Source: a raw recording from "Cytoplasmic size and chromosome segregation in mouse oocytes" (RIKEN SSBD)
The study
The authors artificially halve or double the cytoplasm of mouse oocytes, film them with controls through meiosis I, and ask whether cytoplasmic size affects the spindle and chromosome segregation.

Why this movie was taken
It is one recording of a collection made to compare oocytes of different cytoplasmic size. The file name points to Figure 1C, but whether this oocyte was halved, doubled or a control was not recorded. It was not chosen for what it shows and may be uneventful. Left panel: confocal fluorescence, a maximum projection of 11 planes 4 µm apart. The archive names no markers: green (EGFP channel) is probably spindle microtubules and magenta (mCherry channel) probably chromosomes, both inferred. Right panel: transmitted light, middle plane only. 0.119 µm per pixel, field 53 µm, so a whole oocyte may not fit. 200 frames, about 4.87 min apart, 0 to 968.7 min; the stage at the first frame is not recorded. Jumps of the whole field are probably the microscope re-centring on the chromosomes. Images are smoothed, gamma 0.8, with one fixed contrast per channel, so a weak channel may show mostly background; bleaching is uncorrected. 21 frames are missing and black.

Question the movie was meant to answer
How do the green and magenta signals and the cell change over time in this oocyte, and does cytoplasmic size make a difference to them across the collection?

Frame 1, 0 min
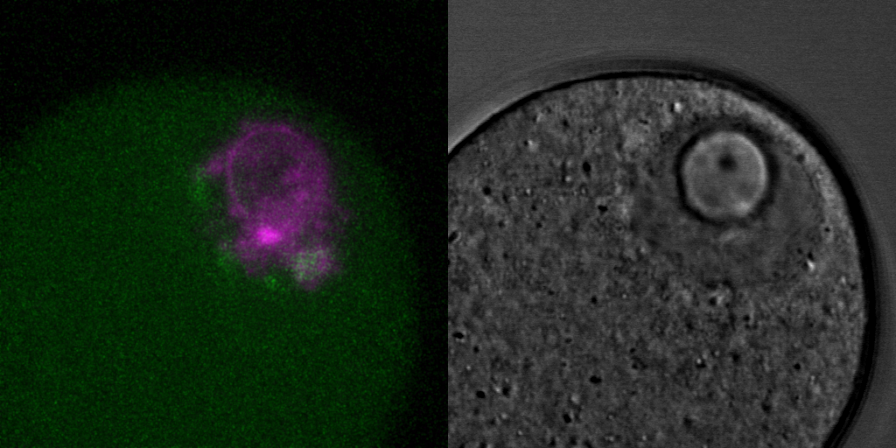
This is a mouse oocyte held in prophase I. Its large nucleus, the germinal vesicle, holds paired homologous chromosomes and one big nucleolus. From other work, rising CDK1 activity breaks down the nuclear envelope on resumption of meiosis. The oocyte has no centrioles, so acentriolar microtubule-organizing centres (MTOCs) and chromosome-driven nucleation build the spindle. The spindle then moves to the cortex, and anaphase I expels one homologue set in a small polar body. Halving or doubling the cytoplasm changes the supply of spindle components and the dilution of nuclear factors, and so might alter spindle form, checkpoint strength and segregation accuracy. This oocyte's treatment is unknown.

The oocyte appears to be still at, or very near the end of, the germinal vesicle stage: a sharp-edged nucleolus about 10 µm across sits in a granule-free nuclear area close to the cortex. The presumed chromosome marker rims the nucleolus, with a brighter clump beside it, resembling the nucleolus-surrounding chromatin of fully grown, competent oocytes. The presumed microtubule marker is diffuse in the cytoplasm, with no spindle; small patches at the nuclear edge are probably MTOCs. The nuclear boundary is too soft here to prove the envelope intact.

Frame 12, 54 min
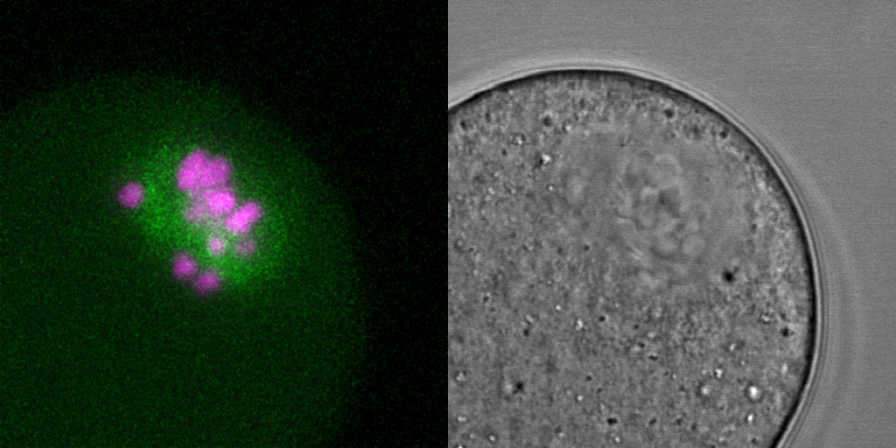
The oocyte has resumed meiosis and begun to build a spindle. The nucleolus was still present at 5 min, but by 15 min it had gone and the chromatin around it had condensed into dense clumps, so germinal vesicle breakdown was completed about then, probably driven by CDK1. This supports the earlier reading that the nucleus was near its end. The cell bulged outward over the chromosomes at 15-24 min and was round again by 34 min; a brief cortical contraction or contact with something outside the field could explain this.

Spindle assembly followed more slowly. The presumed microtubule marker was first concentrated in a faint patch on the inner side of the chromosomes, strengthened around them by 34-44 min, and now fills the spaces between them. MTOCs and chromosome-driven (Ran-GTP) nucleation probably both contribute. No poles or aligned fibres show, so this resembles the early microtubule ball.

Between 44 and 54 min the main chromosome mass loosened into smaller bodies, probably bivalents or groups of them, perhaps pushed apart by growing microtubules. One body has remained about 9 µm from the main mass, yet it borders the microtubule cloud and may still be gathered in. A granule-poor zone persists where the nucleus lay.

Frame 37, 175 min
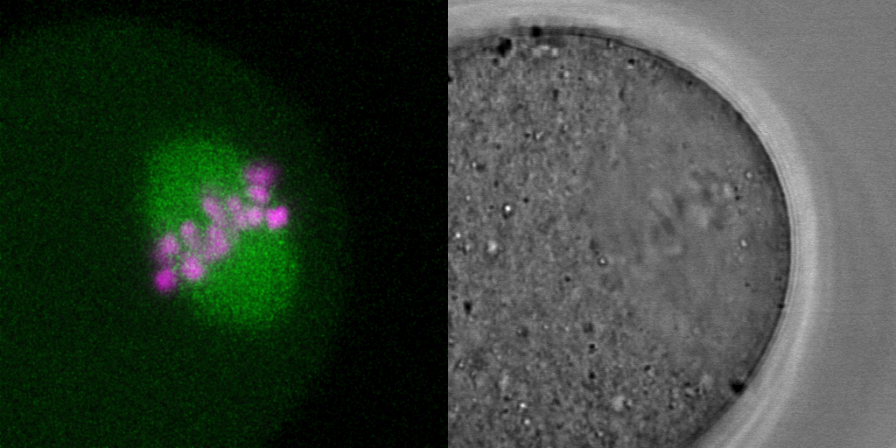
The oocyte has turned its microtubule mass into a bipolar spindle and brought its chromosomes to the equator. Between 54 and 92 min the presumed microtubule marker brightened and stretched into an ellipsoid, while the bivalents separated and spread, largely around its margin. By 117 min they had formed a broad belt between two chromosome-free halves, which tightened into a plate by 175 min. The outlying body stayed apart until about 112 min, then joined the edge of the belt, so it was gathered in.

Known drivers in mouse oocytes are kinesin-5 sliding microtubules apart and MTOCs sorting to the poles, with chromokinesins and kinetochores aligning bivalents. After about 112 min the spindle became shorter (about 29 to 25 µm) and blunter-ended, perhaps becoming barrel-shaped, although tilt could contribute. Some bivalents remain off the plate and none has separated, suggesting late prometaphase I. The spindle lies in a granule-poor zone with its long axis roughly parallel to the nearest surface in projection, its chromosomes about 15 µm beneath it, and shows no clear migration yet.

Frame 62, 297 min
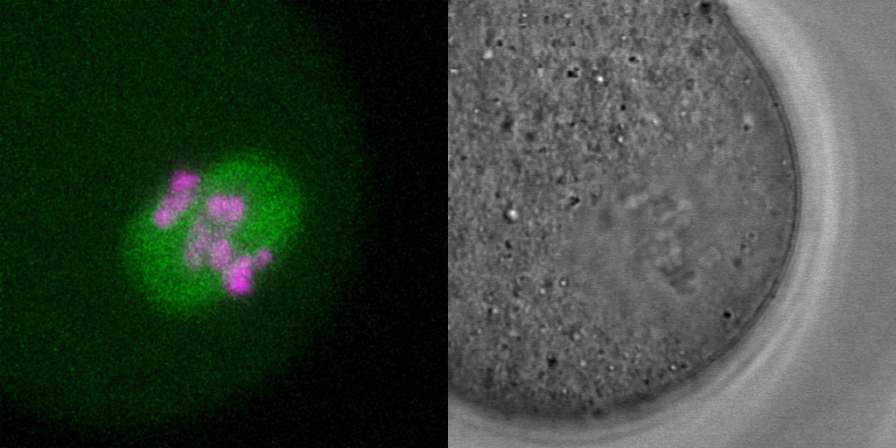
The oocyte is probably reorienting its whole spindle while the bivalents stay gathered around the equator. The plate opened by 248-258 min into a disc of about 20 bodies, matching the 20 bivalents expected in mouse, as the microtubule mass became nearly circular. By 297 min both had narrowed again, with the spindle axis lying roughly perpendicular to its projected direction at 175 min.

This coordinated change fits a view down the spindle axis better than a plate scattering and reforming. Actin- or cortex-based forces could turn the spindle, but whole-oocyte rolling is not excluded. Spindle length has recovered from about 17 µm to about 23 µm, so tilt explains the deep shortening around 250 min. It has not regained the 28-29 µm reached before the plate formed, so either the spindle really shortened as it became barrel-like or it is still tilted.

The plate remains irregular and no homologues have clearly separated, so anaphase has not begun. The chromosomes stay about 13-17 µm from the surface, with no clear cortical approach. The visible arc suggests a diameter near 55-58 µm, against 70-80 µm for typical mouse oocytes (PMC4728387), raising the possibility of a halved oocyte, if this plane is near its equator.

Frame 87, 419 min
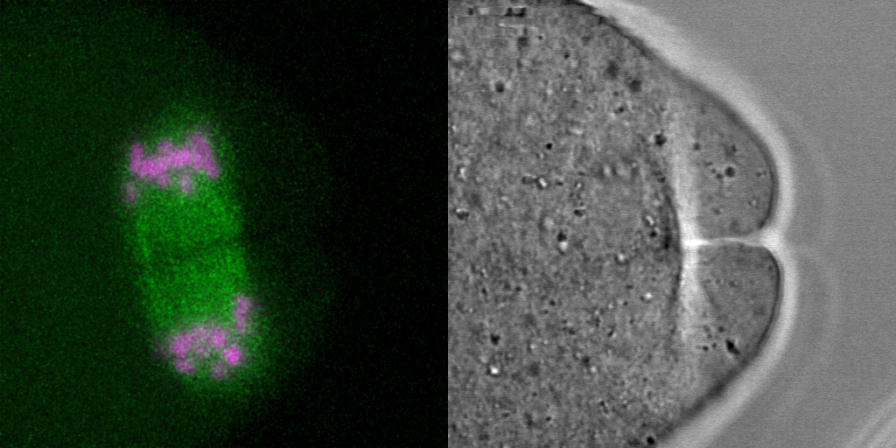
The oocyte has passed into anaphase I and begun cytokinesis: homologues separated between 409 and 414 min, and furrowing followed by 419 min. Before that, the spindle still held loosely aligned bivalents and lay oblique in the cell, about 45-75° from the cell radius at 307-360 min, then came to lie parallel to the nearest surface by 389-409 min. The chromosomes also moved from about 17 to 11 µm from the surface between about 336 and 409 min, consistent with actin-driven spindle migration, and the cell outline became more pointed over them.

The homologue sets were about 9 µm apart at 414 min and are now about 22 µm apart, consistent with APC/C activation and separase cleaving arm cohesin, and the spindle lengthened from about 23 to 36 µm in the same 10 min. The presumed microtubule marker fills the elongated spindle between the sets, and a thin dark line at its midzone probably marks dense antiparallel overlap that excludes the marker. In line with it, a furrow has cut about 10 µm inward between two cortical lobes, one beside each set. Chromatin-driven (Ran-GTP) actin remodelling and signals from the midzone probably shape them.

Some chromatin trails the sets, but this is not proof of missegregation. A parallel spindle favours a large polar body unless it rotates.

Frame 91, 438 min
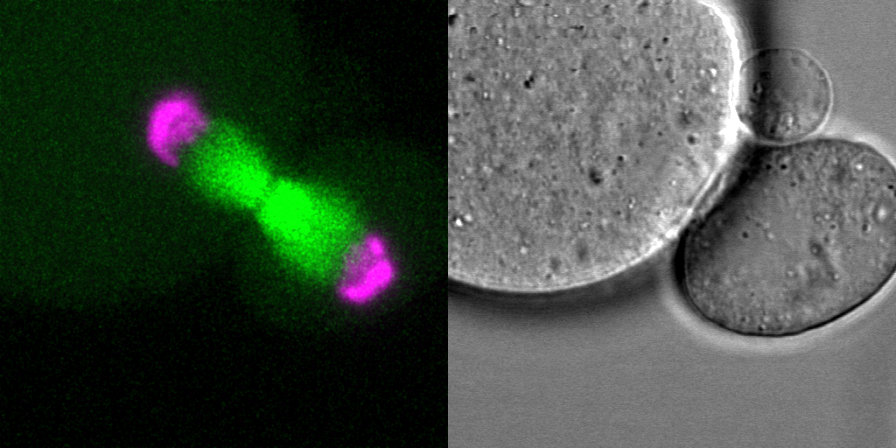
The oocyte has extruded its first polar body, and cytokinesis is nearly finished. Between 419 and 438 min the spindle rotated about 40° in projection, mostly at 419-424 and 433-438 min, leaving it across the boundary with one chromosome set in each cell, as a normal reduction requires. Actin and myosin II at the cortex, with ring closure, probably drove this, although some whole-cell turning is possible.

The central spindle narrowed to about half its width (about 9 to 4.5 µm) as the presumed microtubule marker intensified beside a thin dark gap. A contractile ring is probably compacting antiparallel microtubules into a midbody; abscission is not shown. The sets moved from about 22 to 29 µm apart and compacted, drawing in the trailing chromatin. No lagging chromatin remains visible.

Only one of the two cortical lobes became the polar body. The lobe beside the set that stayed inside had already begun to shrink by 424 min and is now an 11 µm sphere without visible chromosomes. In mouse meiosis II the same sequence is known: two protrusions form, the spindle rotates, and the protrusion over the internalised set collapses (PMC8448345). The polar body, at least 26 by 22 µm, is nearly half the oocyte's apparent diameter. Furrowing began while the spindle still lay parallel to the surface, and in other mouse oocytes furrows that cut deep before a protrusion forms leave large polar bodies (PMC7341875).

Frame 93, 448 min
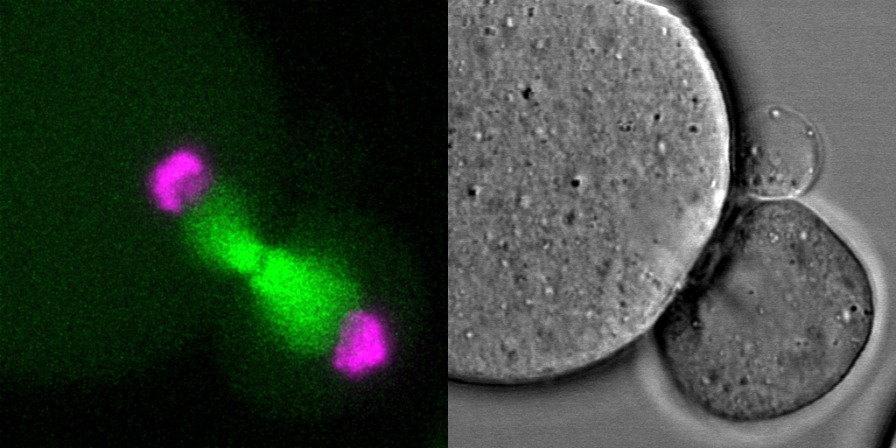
The oocyte is in late telophase I: the two chromosome sets have stopped moving apart while the spindle between them is remodelled. Their separation stays near 29 µm, so anaphase elongation is essentially over, probably because the antiparallel microtubules are now locked in the compacted midzone. The sets look more compact, though the oocyte's set is still curved around its spindle-facing side.

On the oocyte side the presumed microtubule marker has narrowed and dimmed, while the polar-body half remains a broader fan. This probably reflects unequal loss of microtubules outside the central bundle, although tilt or depth could exaggerate it. The thin dark gap still lies at the boundary between the cells, fitting a persistent midbody; marker on both sides cannot show whether the cytoplasm remains connected.

The polar body has rounded to about 26 µm across, probably as cortical tension evens out after furrowing, and remains unusually large. Its chromosome-free neighbouring sphere persists.

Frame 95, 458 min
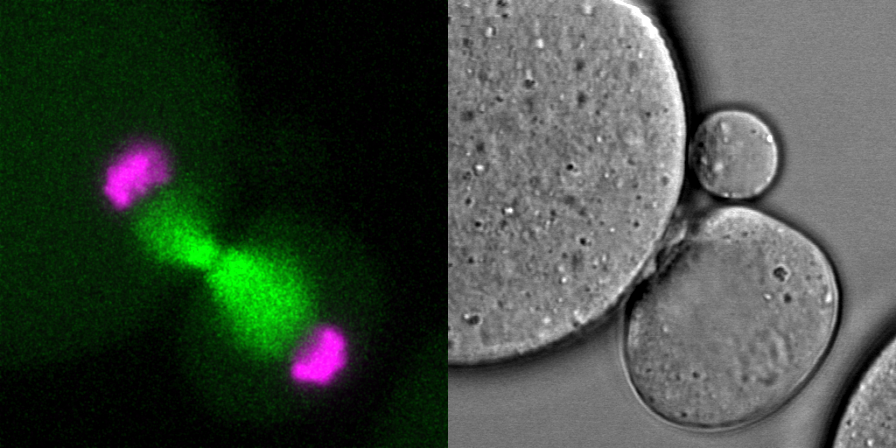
The oocyte remains in late telophase I, and the two cells are settling while still linked by the central spindle. The chromosome sets, each a single compact mass, lie about 31 µm apart, against 29 µm before. Both halves of the spindle appear slightly longer, so the earlier statement that elongation was over may have been premature, although less tilt would look the same.

In the polar body, the presumed microtubule marker is dimmer beside the midzone and more evenly spread through a broad fan. The oocyte half remains narrower. Microtubules are probably depolymerising or splaying away from the central bundle, but the persistent waist, about 3 µm wide, fits a midbody that is still present. Abscission is not shown.

The polar body has a smoother outline, consistent with cortical tension relaxing its shape. The chromosome-free sphere is now round and looks separate from the polar body in this plane, so it is probably a cytoplasmic fragment, though a link out of plane is possible.

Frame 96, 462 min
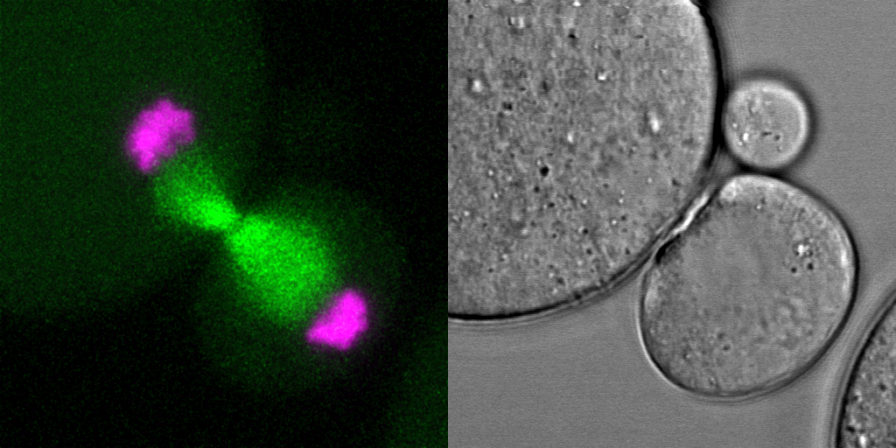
The oocyte has changed little in these 5 min and remains in late telophase I, still joined to its large polar body through the central spindle. The chromosome sets stay about 31 µm apart, so the increase seen at 458 min has not continued. This fits elongation near its end, but one interval cannot exclude slow sliding or a change in tilt.

Both sets remain compact, without the swelling expected of reforming nuclei. This agrees with what is known of mouse oocytes, which normally go from meiosis I to meiosis II without an interphase, as CDK1 activity rises again.

The presumed microtubule marker still forms a broad fan in the polar body and a narrower cone in the oocyte, brightest beside the constricted midzone. The central bundle is probably more stable than the microtubules around it. Granules are sparse where the fan lies in the polar body, probably because the spindle excludes organelles. Abscission is still not shown.

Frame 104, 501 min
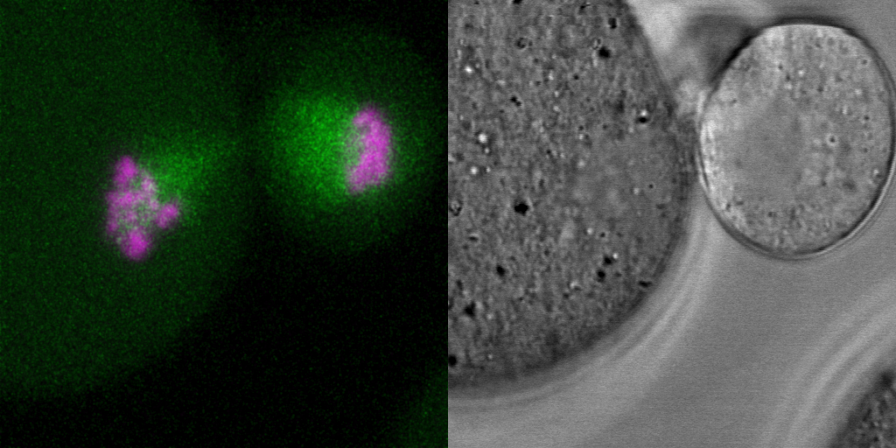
The oocyte is dismantling its meiosis I central spindle and probably entering meiosis II without forming an interphase nucleus. The surrounding microtubules thinned first, leaving a bright midzone bundle until about 482 min. By 497 min only a thin spike remained on the oocyte side, and now no bundle crosses the boundary. This supports a more stable midzone, probably lost as its antiparallel microtubules depolymerised. Abscission may have accompanied this, but a fine cytoplasmic bridge could remain. Bleaching alone would not remove the bundle while the diffuse cytoplasmic marker persists.

From 477 min both chromosome sets loosened. The oocyte's set has now opened into small bodies, probably dyads, with presumed microtubule marker among them. This suggests early prometaphase II, as rising CDK1 promotes new spindle assembly, though no bipolar spindle is visible yet. The polar body keeps a curved chromosome band beside a diffuse microtubule cloud.

The segregation axis turned about 60° along with the polar body, suggesting that the whole pair rolled; tilt probably explains the changing set separation (about 26-31 µm).

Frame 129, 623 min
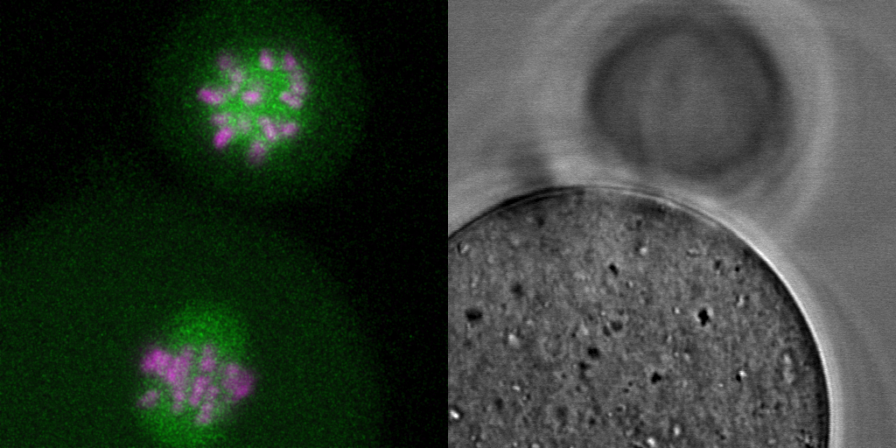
The oocyte has rebuilt a bipolar spindle without forming a nucleus, supporting entry into meiosis II. Assembly was fast: by 511 min, only 10 min after the old bundle was lost, the presumed microtubule marker filled an elongated spindle about 21 µm long, with separate small bodies, presumably dyads, spread through it. By 540 min they were gathering in a central belt, and at 555 min they crossed the bipolar spindle as a plate. The rounder views at 575-604 min are probably partly end-on, and the belt is side-on again now, still ragged. This suggests prometaphase or early metaphase II, with no second anaphase visible; known arrest there depends on Emi2 restraining APC/C.

The large polar body assembled its own elongated microtubule mass just as fast, by 521 min, so it retained enough cytoplasm and spindle components. The mass alternates between elongated and round, probably by turning, and dyads often lie at its margins or ends, perhaps reflecting weaker alignment. A belt with one body left at a pole appeared at 608 min, but it is not seen in the rounder views since, so a stable plate is not yet shown.

The oocyte spindle's depth at the cortex is uncertain: the middle plane shows no clear granule-poor zone where it projects.

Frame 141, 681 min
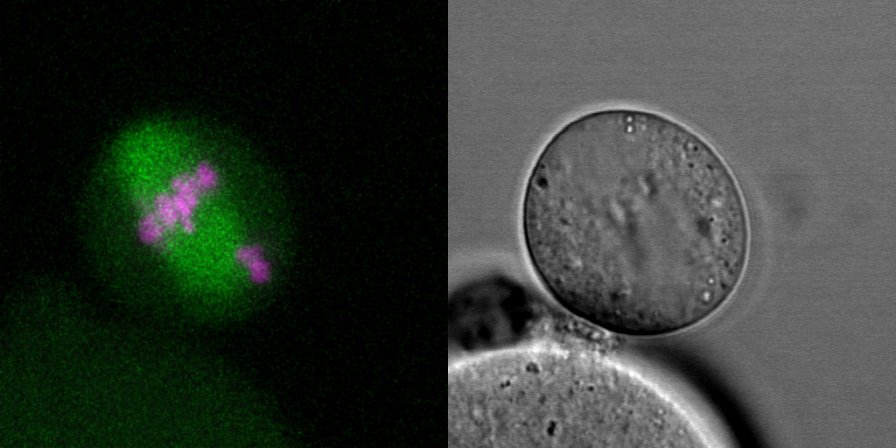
The large polar body has gathered most of its chromosomes into a plate across a bipolar spindle, so it is building a second-meiotic spindle of its own. At 643 min the presumed dyads were strung through the elongated microtubule mass. At 648-652 min most were in a central belt, with single bodies or pairs left near both poles. By 662 min only one polar group remained, so the bodies at the opposite pole had congressed or moved into line with the belt, and the belt is now a plate about 12 µm wide. Kinetochore attachment and chromokinesins probably drive this, though the rounder views at 623-633 and 672 min suggest turning, which also alters apparent plate width.

The remaining group stays near a pole, about 11-12 µm from the plate, so alignment is incomplete. It may be poorly attached and could sustain checkpoint signalling. The spindle, roughly 23-24 µm long, nearly spans the 26 µm cell, and its centre is poor in granules, consistent with organelle exclusion.

The oocyte's own spindle showed no anaphase up to 662 min; it then left the field as the microscope apparently re-centred on the polar body, so its state is now unknown.

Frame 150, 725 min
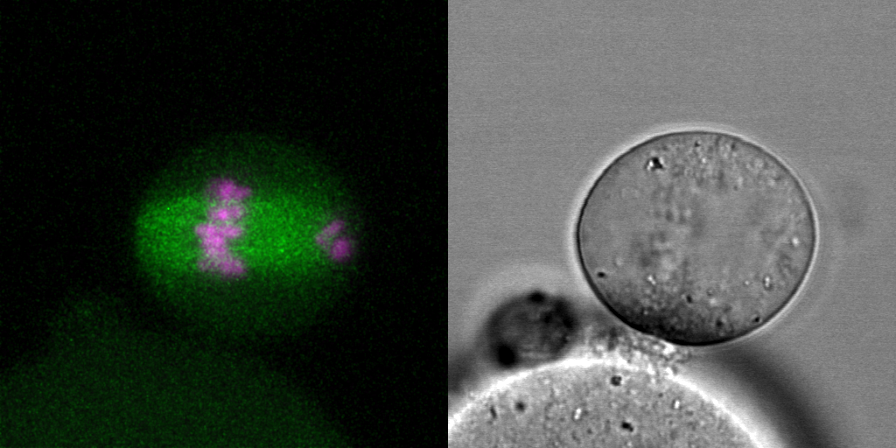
The polar body keeps its second-meiotic spindle in a metaphase-like state with one chromosome group still unaligned, and no anaphase is visible. The main plate loosened at 701-720 min, with one body about 3-4 µm off its edge. By 725 min that body lay in or over the plate again, fitting either continued kinetochore oscillation and correction or a change in viewing angle.

The polar group did not join the plate at any point. It resolves into at least two bodies, probably dyads, and remains about 13-14 µm away. They may lack attachments to the opposite pole and may be helping to sustain checkpoint signalling, although an Emi2-like metaphase II arrest could also hold the plate. The plate lies closer to the opposite pole, so the spindle halves look unequal.

Between 681 and 701 min the spindle turned about 45° in projection. Its length has stayed at about 24 µm, so it spans most of the slightly oval cell (28 by 26 µm) and may be pressing on the cortex. The oocyte's spindle remains outside the field.

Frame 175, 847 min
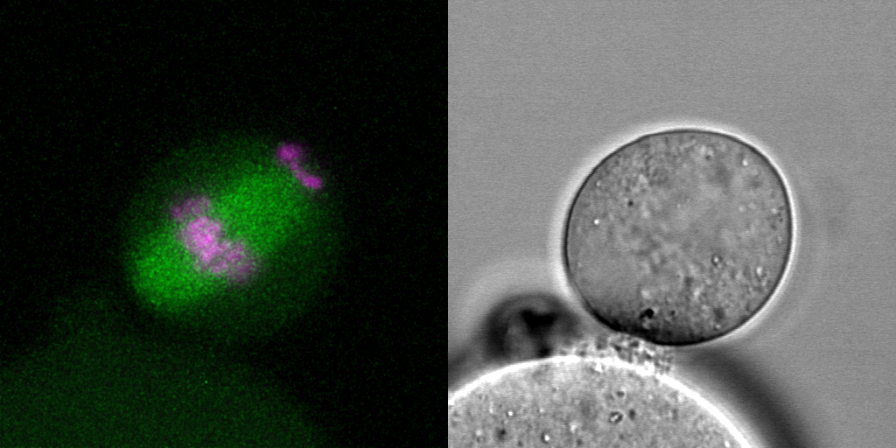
The polar body has held its second-meiotic spindle in a metaphase-like arrest for another two hours, with no anaphase. The main plate stays ragged: presumed dyads project from it at 774, 789 and 828 min, but none travels to a pole, so this is more likely attachment adjustment or changing view than chromatid separation.

The polar group again failed to congress. It remains about 13-14 µm from the plate, at the edge of the presumed microtubule signal. From 774 to 803 min it was clearly two separate bodies, which looked merged again at times and now lie side by side across the pole, so the change is mainly one of viewing angle. It keeps to the end of the longer spindle half, so the asymmetry persists. Checkpoint signalling and an Emi2-like arrest both remain possible causes.

The spindle axis repeatedly changed direction, including roughly 80° between 828 and 847 min in projection. The granule pattern changed too, and the cell's slight elongation followed the spindle closely. This fits rolling of the whole polar body, with the roughly 24 µm spindle perhaps pressing on its cortex, though spindle turning within it is not excluded. The oocyte's own spindle remains out of view.

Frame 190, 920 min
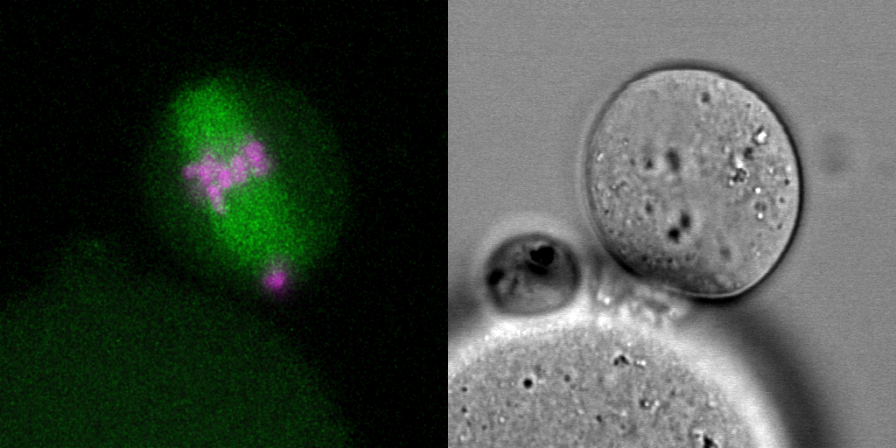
The polar body stays in its second-meiotic, metaphase-like arrest, now about 4 h after its plate first formed. The presumed dyads shift within the ragged plate, and one projects toward the unaligned group at 920 min, but no set separates and the spindle remains about 24-25 µm long. An Emi2-like block, checkpoint signalling or both could still be holding it.

The polar group was clearly two bodies about 4 µm apart at 857-862 min and then overlapped in projection, probably as the view changed. It stays about 14 µm from the plate at the same pole, so this is a lasting failure to congress rather than slow alignment.

The spindle turned steadily, roughly 105° in projection after 857 min, more slowly after 886 min, and has held its direction since about 905 min with that pole on the side facing the oocyte. The cell's long axis followed, from 871 to 920 min, consistent with the spindle pressing on the cortex. Granules cannot be tracked well enough to separate whole-cell rolling from spindle turning.

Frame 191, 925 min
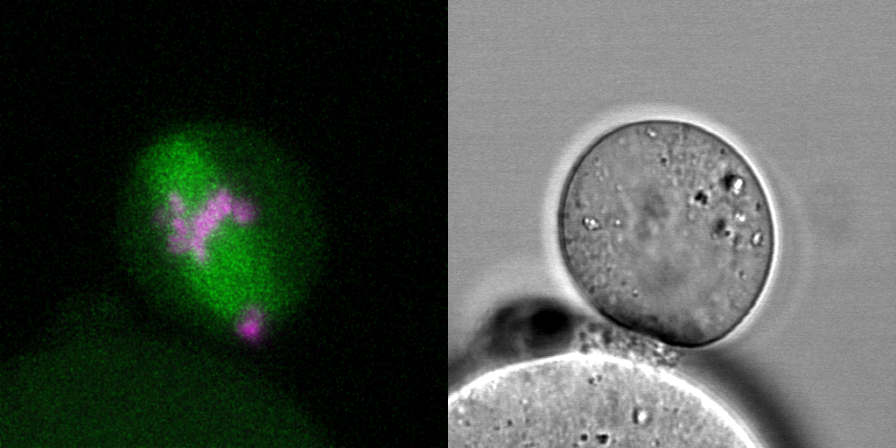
The polar body stays in its metaphase-like second-meiotic arrest, with no real change over these 5 min. Its presumed dyads still form one ragged, bent plate across the spindle, with small shifts that fit kinetochore adjustment or a slight change of view, and no set separates. The spindle keeps its length (about 24-25 µm) and the direction it has held since about 905 min, so the earlier turning has not resumed.

The unaligned group remains about 14 µm from the plate, within about 2 µm of the cortex facing the oocyte. Being so close to the cortex at the very end of the spindle, it probably has few microtubules able to pull it inward, but its attachments cannot be resolved.

The polar body's granules look different mainly because the middle plane now cuts another depth, as the blurred neighbouring fragment also shows. Granular material, possibly extruded cytoplasm, still lies between the polar body and the oocyte, as it has since 681 min. It does not show whether they remain connected.

